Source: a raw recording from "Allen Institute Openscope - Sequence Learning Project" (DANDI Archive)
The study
Head-fixed mice on a running wheel passively watch three 2 s natural movie clips (A, B, C) while two-photon microscopy images four visual cortical areas. Random-order sessions with grey screen come before and after training on the fixed order A-B-C. The collection was made to ask whether cortical neurons come to predict a learned sequence, and whether this is common to several areas.

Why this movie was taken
One random-order recording of many, not chosen for its content; 3 earlier training sessions are on record. Awake male mouse 703100 (143 days, Cux2-CreERT2;Camk2a-tTA;Ai93), primary visual cortex, 271 µm deep, at the session's start. GCaMP6f in upper-layer excitatory neurons brightens when a cell fires. Left: fluorescence. Right: same field as dF/F against each pixel's median in this clip (black 0%, white +99%); speckle is noise. 161 frames, about 0.37 s apart, each averaging 4 raw frames; 1.17 µm per pixel; one plane, smoothed. Onsets (s): B -1.2, grey 0.8, B 2.8, B 4.8, A 6.8, A 8.8, C 10.8, B 12.8, grey 14.8, B 16.8, grey 18.8, B 20.8, A 22.8, B 24.8, A 26.8, A 28.8, C 30.8, A 32.8, grey 34.8, B 36.8, grey 38.8, C 40.8, A 42.8, C 44.8, A 46.8, grey 48.8, B 50.8, grey 52.8, A 54.8, B 56.8, C 58.8. Mean running speed per 3 s: 2-25 cm/s.

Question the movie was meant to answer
Which cells change brightness, when, and does this relate to the clips, grey screen or running?

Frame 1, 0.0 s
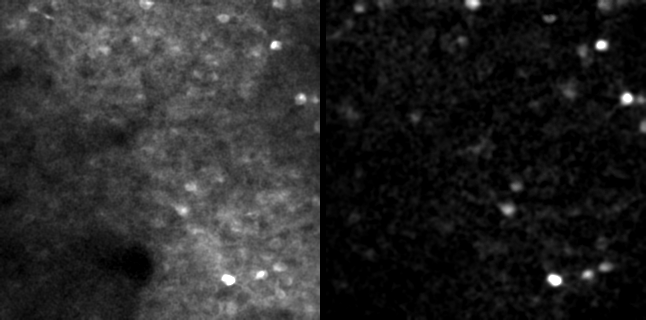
This is a sheet of upper-layer excitatory neurons in primary visual cortex of an awake mouse. These pyramidal cells receive visual drive from layer 4 and from each other, while local inhibition keeps most of them silent at any moment; in mouse V1 generally, running and arousal also alter their gain. Spikes open voltage-gated calcium channels, calcium binds GCaMP6f and the soma brightens within a few hundred milliseconds and then fades more slowly, so each flash is a lagging, blurred readout of firing. The random order of clips and grey lets us ask whether cells follow a particular clip, grey screen or running; because the mouse has had earlier training, expectation could also contribute, though one clip cannot isolate it.

Clip B has been playing for 1.2 s, and the population is firing sparsely. About a dozen somata stand above their own median, the strongest near the lower edge and toward the right side, several reaching the top of the dF/F scale, while the faint cell bodies and neuropil between them stay near baseline. These cells may be answering B, or the previous stimulus or spontaneous drive; repeats of B will test that. The dark gap at lower left is probably a blood vessel, with shading from vessels above dimming the tissue around it.

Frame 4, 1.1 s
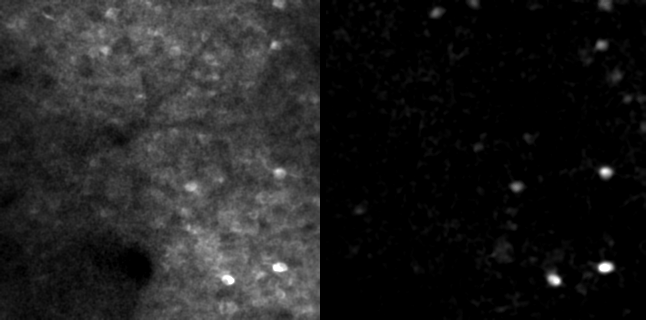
Different neurons take over within about a second, so the population's response is passed among a few cells rather than held by one group. Late in B, a cell near mid-field and one just below it brighten together at 0.4 s, then both decline. Meanwhile the two strong cells toward the upper right fade, the lower one almost to baseline by 1.1 s, as GCaMP6f signal should when firing stops and calcium is cleared. Such brief, staggered events probably reflect each cell's preference for a particular moment or feature of the movie.

Grey replaced B at 0.8 s, and in the first frame after it one quiet soma on the right flashes, a faded one below it flares again, and the bright cell near the lower edge recovers after dimming. An offset response to losing the movie would fit, but so would B's last frames, running or spontaneous firing; later grey onsets can separate these.

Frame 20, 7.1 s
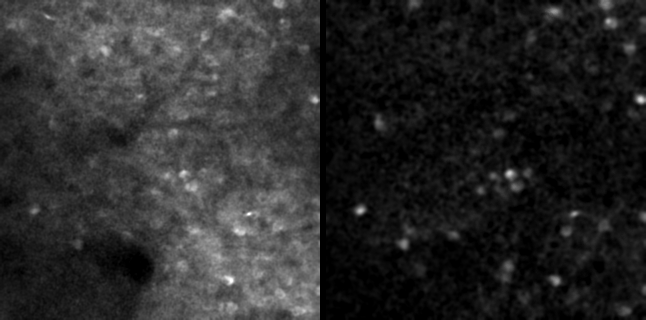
Clip B appears to recruit some of the same neurons each time it plays, while grey lets most of the population fall quiet and the neuropil sink to about 5% below its median. The cells that flashed as grey began fade by 3.0 s, 0.2 s into the next B and too early for much GCaMP6f signal. Near the lower edge two adjacent somata, about one cell width apart, take turns: one, active at 1.1 s, returns during both new Bs and fades as A begins, while its neighbour fires in grey. At 5.2 s the B-active cell also lights thin processes, probably dendrites filling with calcium during a strong burst.

The cell near mid-field that lit 1.6 s into the first B lights again at 4.5 and 6.3 s, 1.7 and 1.5 s into the new Bs, as a cell tuned to one moment of B would. A brighter soma just below it instead fires from about 0.9 s into the first of these Bs and stays lit, with only a dip, through the second, which suggests repeated bursts. Others, such as one beside the lower-edge pair, join only the first, so responses vary.

Just after A starts, a mid-field cluster and the neuropil brighten modestly. Early A drive, late B activity or arousal could each contribute; the field stays in register, so sideways brain movement does not explain the diffuse part.

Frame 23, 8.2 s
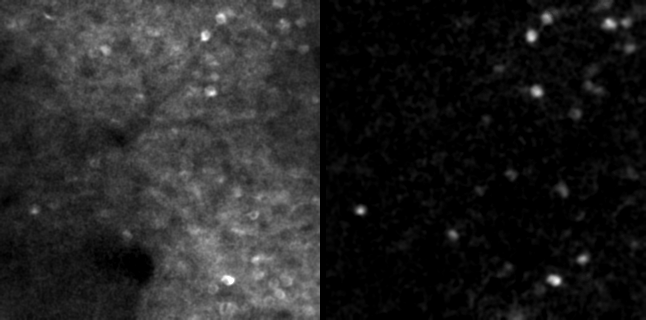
Clip A now drives its own relay of neurons, with one small group replacing another in well under a second. The mid-field cluster, brightest at 7.1 s, is already fading by 7.4 s, when three widely separated somata flash almost together: one near the upper right edge, one right of the cluster and one beside the vessel. All three weaken by 8.2 s, fitting short bursts followed by calcium clearance. Next, a soma in the upper part of the field climbs from 7.8 s, and another above it lights up only at 8.2 s, 1.4 s into A. These staggered onsets probably reflect different moments of the clip, and the repeat of A at 8.8 s will test that.

The diffuse neuropil signal also subsides by 7.8 s, so it was brief, as drive from the clip's onset would be. A soma in the lower-edge pair, apparently the B-active one, dims and then brightens strongly at 8.2 s. If so, it is not exclusive to B. The soma at far left stays active throughout, despite a dip at 7.4 s.

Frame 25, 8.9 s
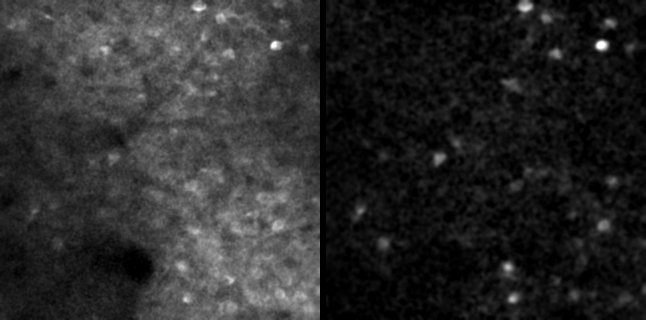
The last moments of the first A recruit yet another set of neurons. At 8.6 s a soma near the upper right flares to the top of the dF/F scale and stays there at 8.9 s. A triangular soma left of mid-field flashes with it, along with thin processes reaching up and to the right, probably its dendrites carrying back-propagating spikes or local calcium entry. By 8.9 s the processes have nearly vanished while the soma has only partly faded, as expected if thin dendrites, with more membrane per volume, clear calcium faster.

The upper-field soma and the lower-edge cell, bright at 8.2 s, drop sharply, and the far-left cell weakens. The neuropil rises over the same two frames, so these cells stop firing while the shared drive grows; a general dimming is not the cause.

At 8.9 s a soma at the top edge and two near the lower edge join in. A has just restarted, only 0.1 s earlier, so these probably reflect the end of the first A.

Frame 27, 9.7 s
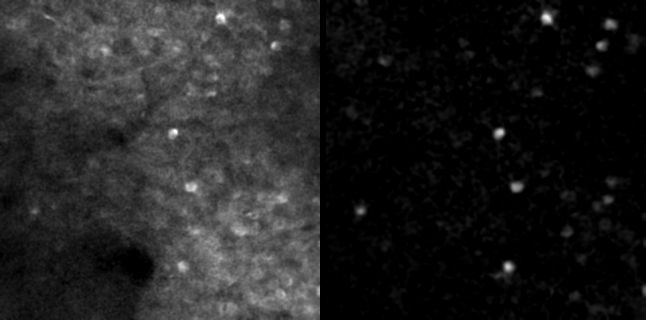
The second A brings in a new set of neurons about half a second after it starts, while the cells from the end of the first A fall silent. By 9.3 s two round mid-field somata have risen together from near baseline, and both remain bright at 9.7 s, either still firing or still clearing calcium. The triangular soma and the top-edge cell have lost most of their signal by 9.3 s, whereas the strong upper-right cell decays over two frames, as GCaMP6f should after a burst. A soma just below the top edge keeps strengthening to 9.7 s.

A cell near the upper-right edge peaks 0.5 s into this A, as it did 0.6 s into the first, which supports clip locking; a neighbour about 40 µm away that flashed brightest with it then barely responds now. The upper cell of the mid-field pair also lit at this phase of the first A, but only about half as strongly, and the lower one had no clear counterpart. Timing therefore repeats better than response size, so trial-to-trial gain or internal state probably matters too.

The neuropil dims by 9.7 s, roughly as it did 1 s into the first A.

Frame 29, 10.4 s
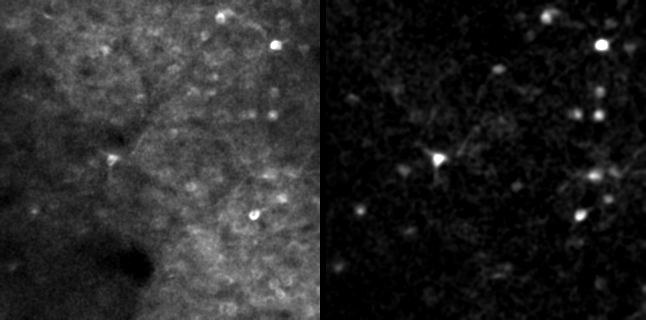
Late in clip A, the cortex appears to replay part of its earlier response, the best evidence so far that some neurons follow particular moments of the movie. The triangular soma left of mid-field is silent at 10.1 s, then flares at 10.4 s, 1.6 s into this A. Its processes reappear up and to the right, as they did about 1.8 s into the first A. The upper-right soma that flared with it then again reaches the top of the dF/F scale. Recurring feedforward drive at this moment of the clip is the simplest explanation, though two repeats cannot exclude coincidental arousal.

The upper cell of the mid-field pair has almost faded by 10.1 s and the lower by 10.4 s, so they stop at different times. On the right, a small group rises from 10.1 s, and a ring-shaped soma, its nucleus dark because GCaMP6f is mostly cytoplasmic, flares only at 10.4 s.

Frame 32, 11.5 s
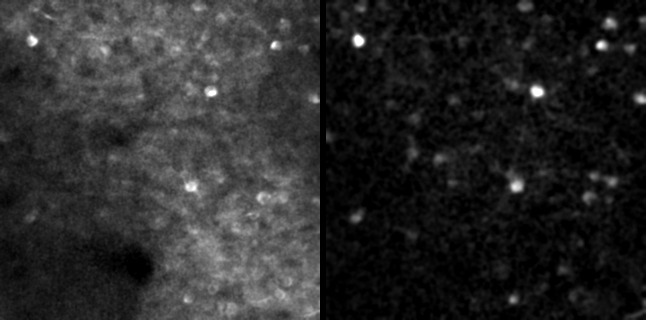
Clip C has taken over from A, and its first clear recruits appear only after the last A responders decay. At 10.8 s, as C starts, a soma up and right of the triangular cell and another near the lower edge flash while the far-left cell strengthens. This is too early for C, so they probably carry the end of A; lower-edge cells also lit as the first A ended. The triangular soma then fades over three frames and the upper-right cell weakens only at 11.5 s, whereas the ring-shaped soma falls within one frame.

A right-hand soma rises at 11.2 s. By 11.5 s, 0.7 s into C, four widely spaced somata brighten abruptly: near the upper left corner, right of centre in the upper field, at mid-field and at the right edge. C's features probably drive them. C after A also breaks the trained order, so surprise could add gain, but later Cs are needed to judge.

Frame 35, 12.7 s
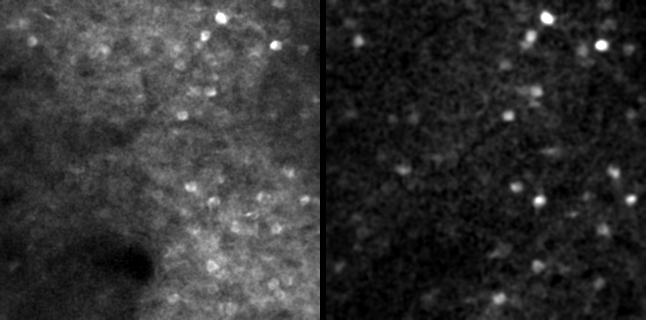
Clip C now works through its own sequence of neurons, and the cells it first recruited stop at different times. The upper-field soma is almost dark by 12.3 s, with a weaker return at 12.7 s, probably a second burst. The upper-left cell stays strong through 12.3 s and then drops, while the mid-field soma declines slowly, which suggests more prolonged firing. A top-edge soma ramps up over three frames from 11.9 s, as repeated spikes would do when calcium enters faster than it is cleared.

Two upper-right neighbours take turns: the left one is active at 11.9 and 12.3 s, then the right one, which had dimmed, flares at 12.7 s. Proximity therefore does not dictate shared timing here.

At 12.7 s, 1.9 s into C, several scattered somata join and the neuropil jumps from about 6% to 10% above its median, the highest so far. B has not started, so late C content could drive this; the mouse also speeds up around now, from a mean of 8 to 18 cm/s, so running or arousal cannot be separated from it yet.

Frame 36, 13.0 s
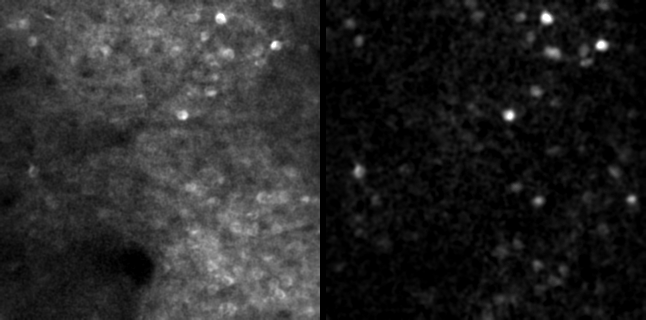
The late-C response is collapsing as the movie switches, while a few neurons carry firing across the boundary. Most somata that joined at 12.7 s, including those at lower right and near the lower edge, lose much of their signal by 13.0 s, and the neuropil sinks with them, from about 10% to 4% above its median. GCaMP6f can fall this far in one frame after a short burst. Mean running is rising across these seconds rather than falling, so the end of a shared visual drive explains so broad a loss better than waning arousal.

Against this decline, the soma right of centre in the upper field strengthens, and the top-edge and upper-right cells stay near the top of the dF/F scale, so they probably fired longer or more recently. New signals appear in a soma near the left edge and a small group at upper right. B began only 0.2 s ago, and retinal, thalamic and indicator delays use up much of that time, so the end of C more likely drove them than B did.

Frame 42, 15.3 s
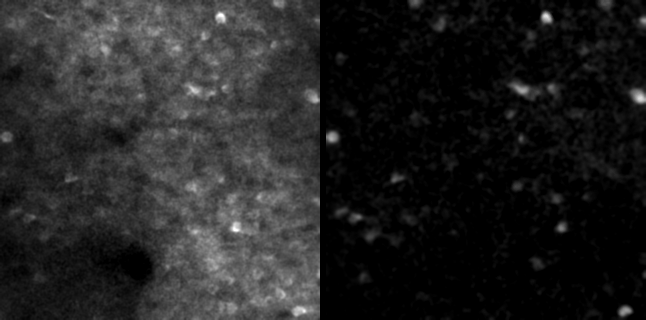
Clip B has started its own relay again, and grey now lets most of it fade. A strong soma near the lower edge, apparently the B-active one, flares 0.6 s into B and fades from 14.1 s as its neighbour up and to the left rises. An upper-field soma climbs to a peak 1.0 s in, while the cell just below it, already firing at C's end, decays only after 13.8 s. The cell near mid-field that lit late in the three earlier Bs flashes again at 14.5 s, 1.7 s in. This supports partly repeatable clip locking. A lower mid-field soma brightens alongside, but it also fired in A and C.

At 14.9 s a triangular soma left of mid-field and a lower-right cell flash, too soon after grey onset (0.1 s) to be driven by it. This triangular soma lies about 55 µm from the late-A one, which stays silent, so it is a different neuron.

From 14.9 s a right-edge soma that had been fading rebrightens, and a left-edge one appears at 15.3 s. An offset response is possible. In the upper field an elongated neighbour of the earlier B cell lights up; the rest of the field keeps its place, so another cell or its processes are firing.

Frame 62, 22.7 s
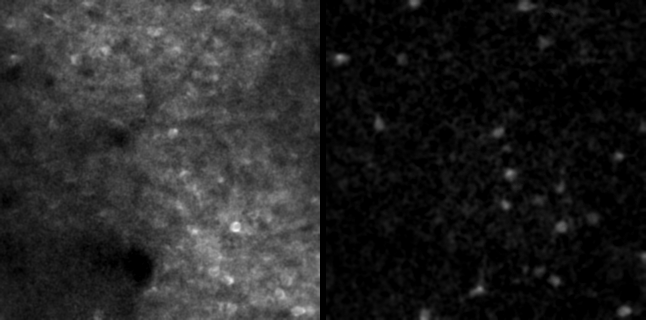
Two presentations of clip B, separated by grey, now give the clearest evidence that some neurons follow particular parts of the clip. A top-edge soma is bright at 17.9 and 21.6 s, about 1 s into each B, but silent late in both grey periods. Near the lower edge, a triangular cell with a thin upward process, probably its apical dendrite, lights in both Bs. A lower-right soma is active at 15.3, 19.0 and 22.7 s, around the end of three Bs; because B is still playing at 22.7 s, late-B content explains it better than an offset response.

The neuropil sinks late in both greys (16.4 and 20.1 s) and rises with B, as expected if the population loses shared visual drive. The mouse keeps running at a mean of 23-25 cm/s from 15 to 21 s, so changes in speed are unlikely to cause this swing.

Other cells ignore these boundaries. A soma near the upper right stays bright from grey through B, then fades by 20.1 s, and a mid-field soma is bright in grey at 20.1 s and in B at 21.6 s. Internal state or recurrent drive probably matters for them.

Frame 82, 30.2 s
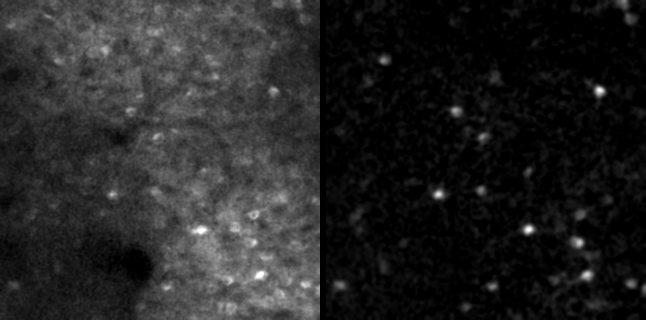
Late clip A now draws an identifiable group of neurons, strengthening the case for clip locking. An upper-right soma, one of the right-hand group that rose at 10.1 s, is dark a second into the first A, nearly saturates at 24.6 s, 1.8 s in, and is still bright 0.5 s after that clip ends, then is absent late in B and early in the next A. It is bright again as that A gives way to another (29.0 s) and 1.4 s into the repeat. An upper-left soma follows it, faintly at 25.3 s. A lower-right soma is active 1.0 and 1.4 s into two As but not at 0.8 s in the other, as expected for a cell tuned to the clip's middle.

The replay is incomplete. The triangular late-A soma flares at 24.6 s but is silent at 28.7 and 30.2 s; the soma lit left of mid-field at 30.2 s lies about 40 µm below it and is another neuron. The ring-shaped cell returns at about a third of its strength at 10.4 s.

One cell near the lower edge does the reverse, active at 22.7, 25.3 and 26.4 s in B but weak or silent in A. A mid-field trio fires at 27.6 s, 0.8 s into A, without matching activity at 23.8 s, so response variability or arousal still matters.

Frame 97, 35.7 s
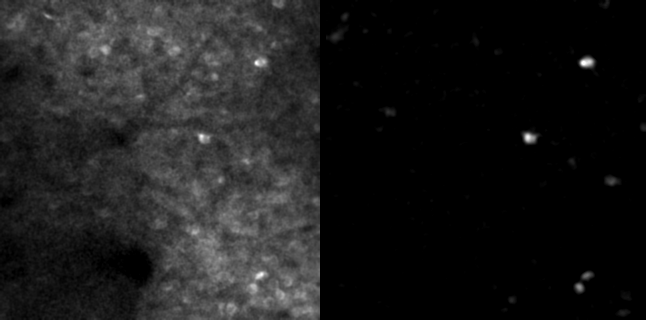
The repeat of clip C recruits cells in similar places and phases to the first, so its relay now looks partly repeatable. The right-hand soma that rose 0.4 s into the first C, with a thin process, saturates 0.5 s into this one and then decays. An upper-left corner soma follows at 1.2 s; it also lit, less strongly, at that phase of the first C, whereas the brightest upper-left cell of that C stays silent. At C's end (32.8 s) top-edge and upper-right somata are bright, a right-hand cell that flashed at the end of the first C flashes again, and the neuropil rises. Mean running is only 7 cm/s here, so late-C content now looks likelier than arousal.

The next A starts weakly, with the neuropil low by 33.9 s, so it sank before grey began. Its late group still answers: the upper-right late-A cell lights at 34.6 s, 1.8 s into A, with several right-hand and lower-right cells, and is only faint by 35.0 s. The triangular cell stays silent.

Grey then leaves few cells active. A lower-right soma, bright late in A, C and A, fades, while two others turn on after 35.0 s, through offset, internal or spontaneous drive.

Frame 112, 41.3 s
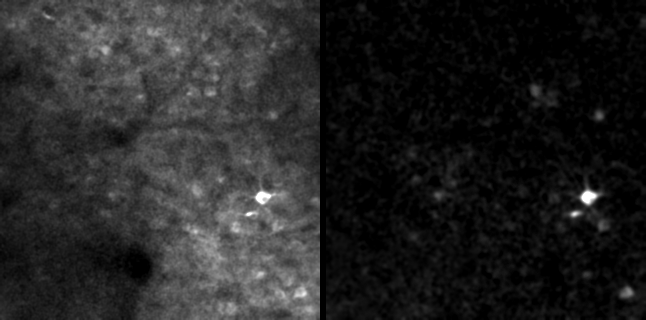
Clip C has triggered its most repeatable response yet. A right-hand soma, undetected 0.6 s before C, saturates 0.5 s into it and lights several thin processes, probably dendrites. The same cell did this at that phase of the previous C and rose at about that time in the first. C has now followed A twice and grey once, so C's early content explains it better than surprise at sequence order. An elongated neighbour brightens with it.

Before this, B recruits two upper-left somata, a top-edge one and a lower-edge one within 0.8 s. The top-edge cell is the one that lit about 1 s into earlier Bs. The upper pair and top-edge cell fade by late B, but a lower-right cell stays lit into grey, too long for indicator decay alone, so it probably keeps firing.

A mid-field soma does the opposite: bright in grey, faint in B, then back, about half as strong, 0.7 s into the next grey, suggesting a grey or offset preference. The upper-right soma active in the first grey does not return. The neuropil again sinks in grey and rises with C.

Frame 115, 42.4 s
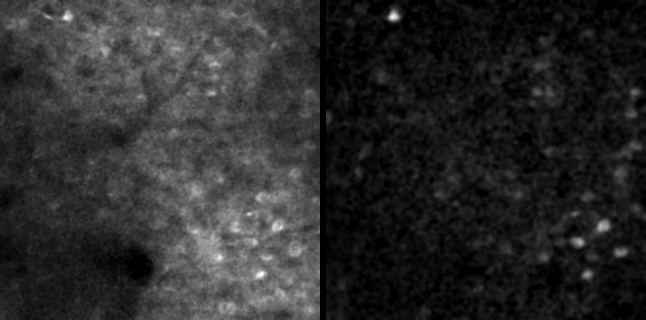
Clip C's relay now runs in several cells in turn, which strengthens the case that C's own content sets their timing. As the early right-hand soma decays over three frames, an upper-left soma saturates 0.9 s into C and fills several thin processes, probably its dendrites. The processes fade before the soma, which is still lit at 1.6 s. A soma right of centre in the upper field flares with it but is almost dark by 1.6 s. The upper-field cell is the one that switched on at this phase in both earlier Cs. The strong upper-left cell is new: it lies about 50 µm from the first C's, which is silent now, so the phase repeats there but the neuron does not. At mid-field, too, the upper neighbour of the earlier C cell responds in its place, and a right-hand one peaks only at 1.3 s.

At 1.6 s firing passes to a group at lower right, with neuropil brightening. Lower-right cells and neuropil also rose late in the first C, so late-C drive is likely, though running could add to so broad a change.

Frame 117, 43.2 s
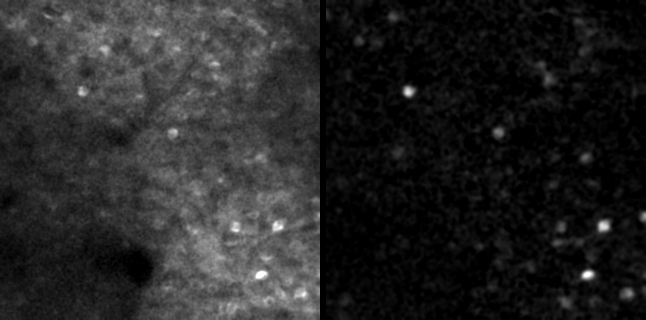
Clip C's relay ends with a last, brief burst of recruitment, and most of it is gone 0.4 s into A. At 42.8 s, just as the clips switch, a second upper-left soma, one right of centre in the upper field, one on the right and an adjacent lower-right pair brighten sharply from near baseline. They appear too early for A, so late C probably drives them; one of the pair also flashed at the end of the previous C. Top-edge and upper-right somata join, and the neuropil peaks at about 7% above its median, a late-C rise seen in both earlier Cs at very different running speeds. Shared visual drive therefore explains it better than running alone.

By 43.2 s the upper-field and right-hand cells have largely faded, fitting short bursts, whereas the second upper-left soma stays bright. Two lower-right somata already active at 42.4 s also persist, one strengthening throughout, which suggests continued firing rather than calcium clearance alone. A soma above mid-field and another at the right edge now switch on. The one above mid-field also lit 0.3-0.6 s into three earlier As, so early A drive is its likeliest cause.

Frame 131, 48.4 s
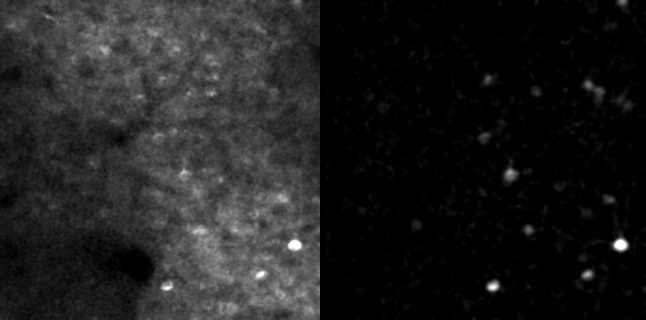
Clip C has rerun its relay a fourth time, with its timing kept but its members partly changed. At 45.8 s, 1.0 s in, the soma right of centre in the upper field lights as in every earlier C. The upper-left soma of the first C saturates again after two silent Cs, together with a top-edge neighbour that had not joined before, and a mid-field soma lights as in the previous C. The right-hand soma that opened the three earlier Cs stays near baseline. By 46.5 s firing has passed to the lower right, where a soma active late in the previous C fires beside a new partner, and the neuropil rises slightly again. C's content thus sets when cells fire more reliably than which ones do.

The surrounding As are quiet about 1 s in (43.9 and 47.7 s), but late A still recruits: at 44.7 s the triangular cell, the upper-right late-A cell and two at lower right light together. At 48.4 s one of those lower-right somata, weak 0.7 s earlier, saturates and fills thin upward processes, probably dendrites, as its firing intensifies late in A. The mid-field C cell also returns then, so it is not exclusive to C. The lower-right cell bright at 43.2 s returns too, despite silence late in this C, so state or trial variability still matters.

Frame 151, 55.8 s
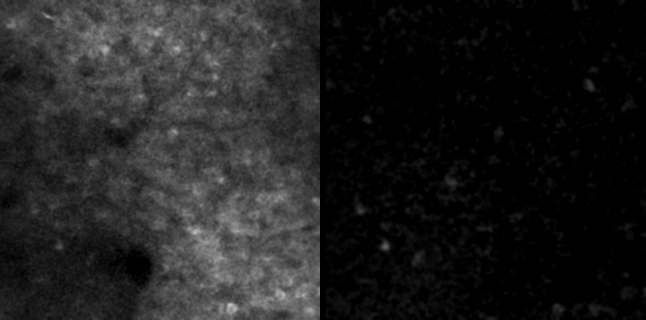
Grey silences most of the network, and only one neuron still looks as if it answers the loss of the movie. By 49.5 s, 0.7 s into grey, the saturated late-A cell at lower right has almost faded, while a mid-field soma and a right-edge one are bright. Both weaken by 1.3 s into B. After the next grey begins, the right-edge cell is bright again at 53.2 s but the mid-field one barely returns; neither is evident at 54.7 s. The right-edge cell also fired in most earlier Bs, so it is not a grey cell. The mid-field soma stays low in the clips; it was strong in the two greys that followed A (35.7 and 49.5 s) and weak or silent in the five that followed B. Late A giving way to a blank screen may therefore drive it, rather than grey itself.

Between these greys, B recruits an adjacent lower-right pair and an upper-left corner soma, with a slight neuropil rise at 52.1 s. A top-edge soma saturates at 50.6 s, just before B starts, so spontaneous or internal drive is likelier than B.

By 55.8 s, 1.0 s into A, almost nothing fires, as in other recent As at this phase, although the mouse is running at a mean of 22 cm/s.

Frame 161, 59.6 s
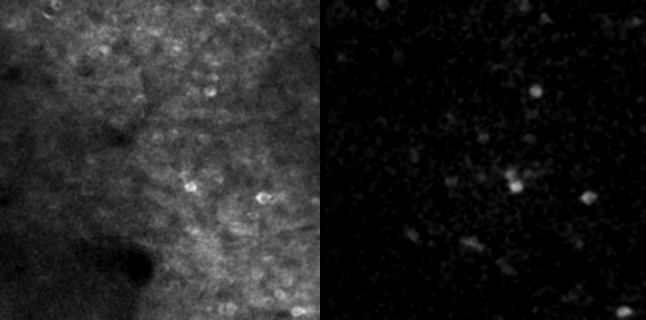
Clip C has again recruited its early relay in order, now after A and B. The right-hand soma lights at 59.2 s, 0.4 s into C, and by 59.6 s the soma right of centre in the upper field and a mid-field one have joined it, at the phases seen in earlier Cs. None of the three is active as C begins, so this pass shows no sign of anticipation in them, although A-B-C is the trained order. The upper-left cells of earlier Cs are faint or silent, but the recording stops 0.8 s into C, too soon to call them absent.

Before this, late A drives three right-hand somata, which partly persist 0.2 s into B while others join. They are the same cells as in earlier late As, and the upper one has now fired late in eight of nine As but at that phase of no other clip or grey, so A's late content explains it better than chance. B is then almost silent at 57.7 s, without the top-edge cell that lit about 1 s into eight of the ten Bs. The mouse is still running at about 20 cm/s, so slowing does not account for it; lower gain or trial variability probably does. Late B recruits a few cells, including the mid-field soma's upper neighbour, which fades by 58.8 s and returns weakly in C.

